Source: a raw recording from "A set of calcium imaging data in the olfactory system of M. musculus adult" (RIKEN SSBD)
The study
The collection uses in vivo two-photon imaging of GCaMP (variant not recorded) in adult mice, in sensory neurons, their axon terminals in glomeruli, and mitral/tufted cells. It was made to compare activity during nasal airflow with activity during odors at several dilutions.

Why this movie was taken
It is one trial of many, an increase in nasal airflow (rates unknown); an amyl acetate trial of a similar strip is listed beside it. The tissue is olfactory bulb glomeruli, with signal inferred to be from mitral/tufted cell dendrites. Artificial sniffing is inferred at one cycle per 0.6 s. Both panels show the same 509 x 24 µm strip. Top, gray: fluorescence, lightly smoothed. Bottom: dF/F against the mean of 36-41 s, blurred by 4 µm: black no change, red +30%, yellow +80%, white +150% or more, blue -25%, cyan -50%. The 264 frames, each the mean of 3 scans and 0.106 s apart, cover 36.0-63.9 s of a 70 s recording. Stimulus times are not recorded; onset near 43 s is inferred from other trials in the series, offset unknown. There is no motion or bleaching correction, so drift or fading can mimic signal.

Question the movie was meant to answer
Does glomerular calcium change when nasal airflow is increased, and if so where, when and in which direction?

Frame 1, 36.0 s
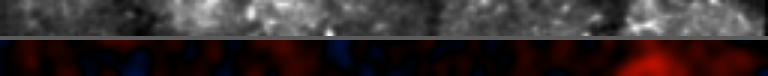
Each olfactory glomerulus is a ball of neuropil where the axons of sensory neurons sharing one odorant receptor release glutamate onto the apical dendrite tufts of mitral and tufted cells, while periglomerular and short axon cells inhibit both sides. GCaMP, here probably in mitral/tufted dendrites, brightens when spikes and synaptic input let calcium in. In other work, many sensory neurons also respond to the pressure of airflow itself, and inhibition between glomeruli can push output neurons below their resting activity. Faster airflow without odor could therefore excite some glomeruli and suppress others, and this trial tests for both.

The strip crosses several patches of mottled, brightly labelled neuropil, probably separate glomeruli, divided by darker gaps that may be periglomerular cell bodies or vessels. The inferred stimulus is about seven seconds away, yet the tissue is not silent: in the bright neuropil beyond the dark gap near one end, calcium averages about 9% above baseline and reaches about 25% in the tufts nearest the gap, while most other neuropil stays within a few percent. This local rise is probably spontaneous or sniff-driven firing in the tufts of one glomerulus, although one frame cannot exclude a small tissue shift. Any airflow response must be judged against this ongoing activity.

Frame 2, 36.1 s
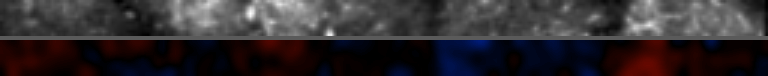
The glomeruli are still idling well before the inferred airflow change, and their resting calcium is fluctuating rather than responding. In the bright neuropil that stood out earlier, calcium remains above its baseline average, but the rise has weakened from about 9% to 4% overall, and from about 25% to under 15% in its brightest tufts, within a tenth of a second. The neuropil's texture stays in place, so a sideways shift is unlikely. The tufts may be between bursts of input, with calcium being cleared; the drop is quick for GCaMP, which often decays over several hundred milliseconds, so slight movement in depth may add to it.

The dimmer neuropil on the near side of the dark gap falls from about 2% above baseline to 3% below, most clearly at its far edge. A change shared across a whole patch about 100 µm wide is larger than frame noise averaged over that area, so it is more likely a trough in sniff-locked drive, or brief inhibition, than photon flicker. Only a recurrence about every 0.6 s would separate a sniff rhythm from an isolated dip.

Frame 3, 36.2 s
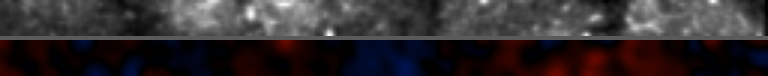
The glomeruli are still at rest, and nothing here looks like a response to airflow. In the dimmer neuropil beside the dark gap, calcium has recovered from about 3% below baseline to about 3% above it, more so close to the gap. The next dim neuropil along does the opposite and slips about 3% below.

These swings are small, but each is shared across a whole patch of neuropil and exceeds the frame noise averaged over that area, so photon noise alone is a poor explanation. A quick dip and recovery fits a trough between two sniff-paced inputs better than lasting inhibition, which GCaMP would report slowly. The opposite change next door could mean that neighbouring glomeruli are driven at different phases of the sniff, although slight depth movement remains possible.

The bright neuropil beyond the gap stays about 3% above its average, weaker and patchier than before, as expected if calcium from earlier tuft activity is being cleared. Any airflow effect must exceed and outlast such resting swings.

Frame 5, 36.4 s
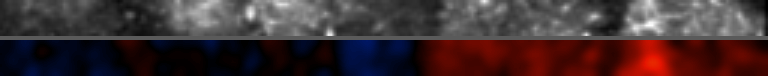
The output neurons' tufts on both sides of the dark gap have just been excited together, most likely by one cycle of sniff-driven sensory input, since the inferred airflow change is still over six seconds away. Calcium climbs over two frames, to about 11% above baseline across the dimmer neuropil and 14% across the brighter neuropil, reaching about 35% in its brightest tufts beside the gap. The rise stops sharply where the next dim neuropil begins, as expected if input is confined to particular glomeruli. That edge and the stable texture argue against a field-wide artefact, though a local depth shift remains possible. The earlier elevation was fading until 36.2 s, so this may be the next beat of a 0.6 s rhythm, which needs more cycles to confirm. In other work, mouse sensory axons and mitral and tufted cells lock to the sniff even without odor [PMC7378796].

The adjoining dim neuropil dips about 5% below baseline while its neighbours peak, which could reflect a different sniff phase or weak inhibition.

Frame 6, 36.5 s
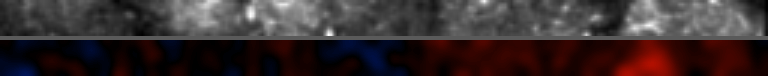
The tufts on both sides of the dark gap are relaxing after their brief shared rise. In the dimmer neuropil, calcium falls from about 11% above baseline to 5%, and the brightest tufts beside the gap, which still stand out most, drop from about 35% to just over 20%. If a burst of sensory input drove the rise, that input has stopped and the dendrites are clearing calcium.

Losing about half of the signal in a tenth of a second requires a fast GCaMP variant, so a small change in depth could contribute. Sideways movement does not: the unresponsive neuropil holds its position to within about 0.1 µm. The adjoining dim neuropil, which had dipped, moves back toward baseline in the same frame. Inhibition lifting as its neighbours quieten could explain that, as could a glomerulus driven at a different phase of the sniff, or tissue returning from a slight depth shift. Repeated rises at the sniff interval would favour the neural explanations.

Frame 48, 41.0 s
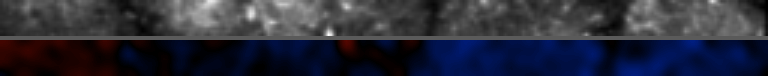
The dimmer glomerulus beside the dark gap has kept a regular rhythm since 36.5 s, so resting nasal airflow is already driving its tufts. Its calcium rises and falls by about 13% roughly every 0.60 s, over some seven cycles, matching the inferred artificial sniff. The latest beat takes it from about 10% below baseline to 5% above near 40.6 s, then back to about 7% below. Each inhalation probably triggers a brief volley of sensory glutamate; in other work mitral/tufted bursts also follow respiration without odor [PMC5179112]. The brighter glomerulus beyond the gap follows the same beat more weakly.

The adjoining dim neuropil keeps the same rhythm at about half the size but in opposite phase, which suggests neighbouring glomeruli tuned to different parts of the sniff, or inhibition between them. Sideways movement is under 0.1 µm, too small to explain swings this broad, though slight breathing-linked depth movement could add to them.

Under the rhythm, the bright glomerulus has sunk from about 8% above its average to 4% below since the first second. Baseline includes that early activity, so quiet tufts read slightly negative without active inhibition.

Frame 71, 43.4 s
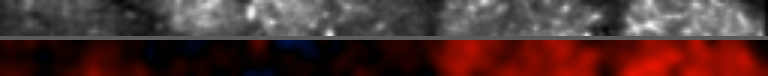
The tufts on both sides of the dark gap have just been excited together, the first candidate airflow response, arriving shortly after the inferred onset near 43 s. Within one frame the dimmer glomerulus swings from about 6% below baseline to 16% above it, and the brighter one climbs from 3% to 20%. The rise starts from a trough of the 0.6 s resting rhythm, where the next sniff-driven volley was due. If airflow is the cause, mechanosensitive sensory neurons probably fired a stronger, synchronous volley onto both sets of tufts.

One beat earlier, from about 42.9 to 43.1 s, the two behaved differently: the brighter glomerulus rose to about 10%, its largest beat for several seconds, while the dimmer one only returned to baseline. They therefore seem to be separate glomeruli that share input on some sniffs. The remaining neuropil stays near baseline, apart from a 4% rise at the far end, so excitation is selective and no broad suppression appears.

Both glomeruli now exceed their earlier averages, although the brightest tufts only match their first bout. An airflow-induced depth shift remains possible; persistence or repeats should tell.

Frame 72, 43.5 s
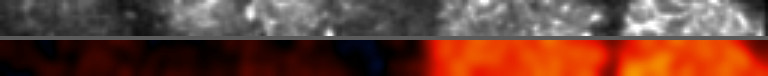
The tufts of both glomeruli beside the dark gap are still being driven, and their calcium now clearly exceeds the resting fluctuations. In a tenth of a second it climbs from 16% to about 41% above baseline in the dimmer glomerulus, and from 20% to about 43% in the brighter one, with its strongest tufts near 60%. This two-frame climb fits a synchronous volley of sensory glutamate, probably amplified by mitral/tufted dendritic spikes and reported with GCaMP's own lag.

Both glomeruli brighten throughout with their texture intact, while the gap between them rises less and the adjoining dim neuropil stays near baseline. A depth shift is therefore now a poor explanation. The sharp boundary favours receptor-specific input, with airflow sensitivity differing between glomeruli. Farther along, one patch of the brighter neuropil lifts by about 6%, just beyond its resting fluctuations, so a third glomerulus may be joining weakly. No broad inhibition is evident. Timing supports airflow as the cause, but later cycles must show whether this is sustained.

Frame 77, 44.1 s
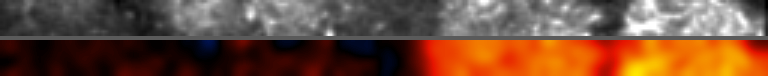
The tufts of both glomeruli beside the dark gap have gone through a full cycle of excitation and partial recovery, and a second volley is arriving. Calcium peaks at 43.6 to 43.7 s, at about 52% above baseline in the dimmer glomerulus and 64% in the brighter one. It sags to about 35% and 53% by 44.0 s, then turns upward again in both. The two upswings start about 0.64 s apart, close to the resting rhythm's 0.60 s, so each artificial inhalation probably delivers a fresh burst of sensory glutamate.

Calcium never returns to baseline between them, because the next burst comes before the dendrites and GCaMP have cleared the last. Successive sniffs thus hold calcium at a raised level, which makes a lone spontaneous bout unlikely.

A third glomerulus in the brighter neuropil farther along joined weakly and briefly, reaching about 10% near 43.75 s and fading to about 5%. The same patch responds strongly to amyl acetate in a companion trial, so this is probably real, weak airflow drive rather than stray light. The adjoining dim neuropil stays near baseline, and no lasting inhibition is evident.

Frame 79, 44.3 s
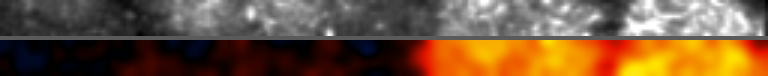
The second volley is now reaching its crest in both glomeruli beside the dark gap, so the tufts are held in a raised calcium state rather than climbing further. Most of the rise comes in the first tenth of a second, taking the dimmer glomerulus from 47% to 58% above baseline and the brighter one from 56% to 62%; the next frame adds little. A brief burst of sensory glutamate followed by clearance would give this shape.

The second crest slightly exceeds the first in the dimmer glomerulus, 58% against 52%, and equals it at 64% in the brighter one, although both began from a much higher level. The added calcium is therefore smaller this time, possibly through sensory adaptation, presynaptic inhibition, transmitter depletion or an indicator responding less steeply at higher calcium.

The strongest patches within each glomerulus stay in place, perhaps where responsive dendrites are densest. The weak rise in the third glomerulus has faded to about 4% without a second peak, so it followed the first volley only. The adjoining neuropil stays near baseline, so strong excitation remains selective.

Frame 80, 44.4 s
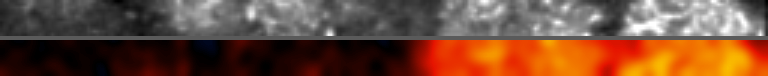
The tufts of both glomeruli beside the dark gap have passed the crest of the second volley and are clearing calcium. The dimmer glomerulus falls from 58% to about 46% above baseline, and the brighter one from 64% to about 54%. The two fall together while their bright dendritic texture holds its place and only dims, so a pause in shared sensory drive explains this better than sideways movement. Feedback inhibition from periglomerular cells may help end the burst, but the frames cannot separate it from passive clearance.

The crests of the two volleys lie roughly 0.6 s apart, like their upswings and like the beats before the response, which strengthens the case for sniff-locked input. A drop of about 10% averaged over a whole glomerulus is far above noise, so the clearance is real and fast.

The weak dips at the far end have mostly gone, and the remaining glomeruli stay within a few percent of baseline, so those dips were not lasting inhibition.

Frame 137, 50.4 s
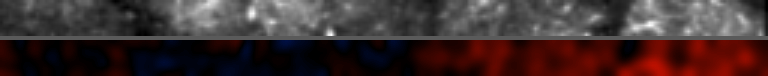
The tufts of both glomeruli beside the dark gap have lost the raised calcium state of the early response, yet each sniff still excites them. Averaged over a sniff, the dimmer glomerulus falls from about 46% above baseline near 44 s to 26% by 46 s, 15% by 48 s, then levels off near 11%. The brighter one falls sooner, from 55% to 32% by 45.4 s, but recovers briefly near 49 s, when its tufts beside the gap reach almost 40%; the two can therefore be driven differently.

The pulses shrink much less than the plateau: in the dimmer glomerulus they still swing by about 19%, against 13% at rest. In the last sniff it rises from 3% to 21% in two frames, then falls to 9%. Calcium now largely clears between volleys. The gradual decline, without a step, suits sensory adaptation or growing presynaptic inhibition under continued airflow, but without the offset time a return to lower airflow cannot be excluded.

Elsewhere, calcium stays within a few percent of baseline. The adjoining dim neuropil keeps its small opposite-phase rhythm, so there is no clear lateral inhibition.

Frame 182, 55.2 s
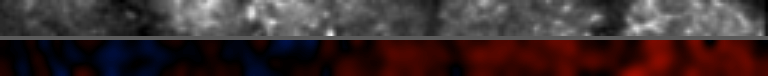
The tufts of both glomeruli beside the dark gap are still driven in discrete volleys, with the same sniff rhythm as five seconds ago but on a slowly sinking level. Averaged over a sniff, the dimmer glomerulus has gone from about 12% to about 5% above baseline, and the brighter one from 14% to about 9%. In this latest sniff-length interval the dimmer glomerulus dips to 3% below baseline, climbs to 16%, holds for one more frame, then falls to 8%; the brighter one moves with it, from 4% to 17% and back to 10%. This fast rise and near-complete clearance fits one burst of sensory glutamate per artificial sniff.

Compared with rest, these swings are only a little larger in the dimmer glomerulus, about 15% against 13%, but about half as large again in the brighter one. Continued airflow with adapted sensory neurons and a partial return to lower airflow both remain possible.

The adjoining dim neuropil brightens by 5 to 7% as the crest fades and dims during it. This opposite phase was present before onset, so it reflects a standing sniff-phase difference or depth movement rather than new lateral inhibition.

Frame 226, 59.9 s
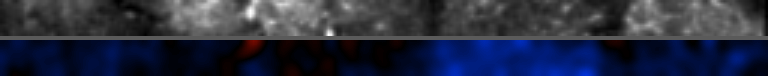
The drive to both glomeruli beside the dark gap has dropped abruptly, taking their tufts below resting calcium. After a last full volley near 55.0 s, the next beat reaches only 5% in the dimmer glomerulus; its calcium then falls through baseline to 11% below within about 0.3 s, by 55.95 s. It is lowest near 57 to 58 s, at 13 to 17% below, and now sits at 8 to 15% below; the brighter glomerulus lies about 4 to 11% below. The sniff rhythm continues, with swings of only about 6%.

This step probably marks airflow falling back. In a companion odor trial of the same strip, excitation ends at almost the same time, which supports a common stimulus offset near 55 s. Adapted sensory terminals releasing little glutamate, or lasting presynaptic or feedback inhibition, could then hold calcium below rest.

The fall stops sharply at the adjoining neuropil, so uniform bleaching cannot explain it. The dimmer glomerulus's fine texture also changes from about 56.5 to 59.5 s, when a small process at its edge lengthens and brightens, so slight depth movement may deepen the minimum. The step came first and outlasts it.

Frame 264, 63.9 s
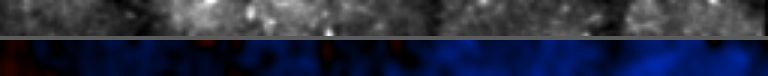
The tufts of both glomeruli beside the dark gap remain in a low calcium state four seconds later, but they still receive weak sniff-paced input. The dimmer glomerulus averages about 12% below its pre-stimulus level and swings between 8 and 15% below; the last beat is rising as the movie ends. Its rhythm keeps the 0.60 s period at about half the resting size. The brighter glomerulus has sunk to about 10% below, with even smaller swings, so the two are now nearly matched. This persistence makes a random lull unlikely; weaker release from adapted terminals, or lasting presynaptic inhibition, fits better.

The adjoining neuropil keeps its opposite-phase rhythm at nearly its resting size, so sniffing itself has not stopped. The change is therefore local to the glomeruli that responded. Dips of 2 to 4% elsewhere mean slow fading may contribute a little.

Overall, the trial supports strong, sniff-paced excitation of two glomeruli soon after the inferred onset, adaptation, and an abrupt loss of drive about 12 s later. The late fall below baseline is not proven inhibition, and repeated trials must confirm that airflow caused the response.

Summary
In each glomerulus, sensory axons excite mitral/tufted tufts while local interneurons restrain them; GCaMP, probably in those tufts, reports the balance. From 36 to 43 s, resting airflow already paces the two glomeruli beside the dark gap: the dimmer one swings by about 13% every 0.60 s, the brighter one by about half as much, and the adjoining dim neuropil keeps the same rhythm in opposite phase.

At 43.4 s both glomeruli were excited abruptly on the sniff beat, reaching 52 and 64% above baseline by 43.7 s. Volleys overlapped into a raised plateau that decayed over about four seconds. A third glomerulus farther along rose weakly, to about 10%, for half a second. By 50.4 s, pulses of about 20% rode on a level near baseline. Between 55.6 and 55.95 s the dimmer glomerulus stepped to 11% below baseline. It was lowest, at 13 to 17% below, around 57 to 58 s, when slight depth movement may have added, and stayed about 12% below to 63.9 s. In an amyl acetate trial of the same strip, excitation ends at nearly the same time, so the step probably marks stimulus offset and the earlier decline was probably adaptation under continued flow. Sniff-paced lifts persist afterward at about half their resting size.

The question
Partly. Calcium increases strongly in two neighbouring glomeruli shortly after the inferred onset (43.4 to 44.4 s; clearest at 43.5 s), and weakly and briefly in a third, while the adjoining neuropil stays near baseline. The response is therefore selective, excitatory, sniff-paced and adapting, with pulses remaining at 50.4 and 55.2 s. A second change, downward, begins near 55.6 s in both main glomeruli and persists at 59.9 and 63.9 s. Its suddenness and sharp border argue against bleaching or drift as the main cause, although dips of 2 to 5% elsewhere mean fading may add to it. No clear suppression appears during the excitation. One trial without recorded stimulus times cannot prove that airflow was the cause.

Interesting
1. The dimmer glomerulus drops abruptly below baseline after about 12 s of raised activity, and its sniff rhythm halves. In the odor trial, the brighter glomerulus is driven much harder and afterwards sits about 14% below baseline with almost no rhythm, while the dimmer one, suppressed by about 10% during odor, recovers its full rhythm. The late low state may thus follow a glomerulus's own excitation, through adapted terminals or presynaptic inhibition. In other work, suppressed tuft calcium usually accompanies reduced glutamate input [PMC8059884]. I am confident of the drop, not its mechanism. Logged airflow, glutamate imaging and GABA-B block would test it.

2. The plateau fades faster than the sniff-paced pulses. From 44 to 50 s the dimmer glomerulus's average falls about fourfold, while its pulses shrink only from about 27% to 19%. Adaptation may remove sustained drive while preserving sniff timing. I am moderately sure, because GCaMP kinetics blur pulse size. Comparing terminals with tufts, and varying sniff interval at fixed flow, would show where this arises.

3. The two glomeruli respond together to airflow but oppositely to amyl acetate, which excites the brighter one and lowers the dimmer one. They are therefore separate functional units, and the dark gap is not just a vessel crossing one glomerulus. Their sensory neurons probably differ in odor tuning but share airflow sensitivity. I am confident that they are separate, from one odor trial, but not of the shared mechanosensitivity. Axon-terminal imaging and receptor-tagged axons would test it.

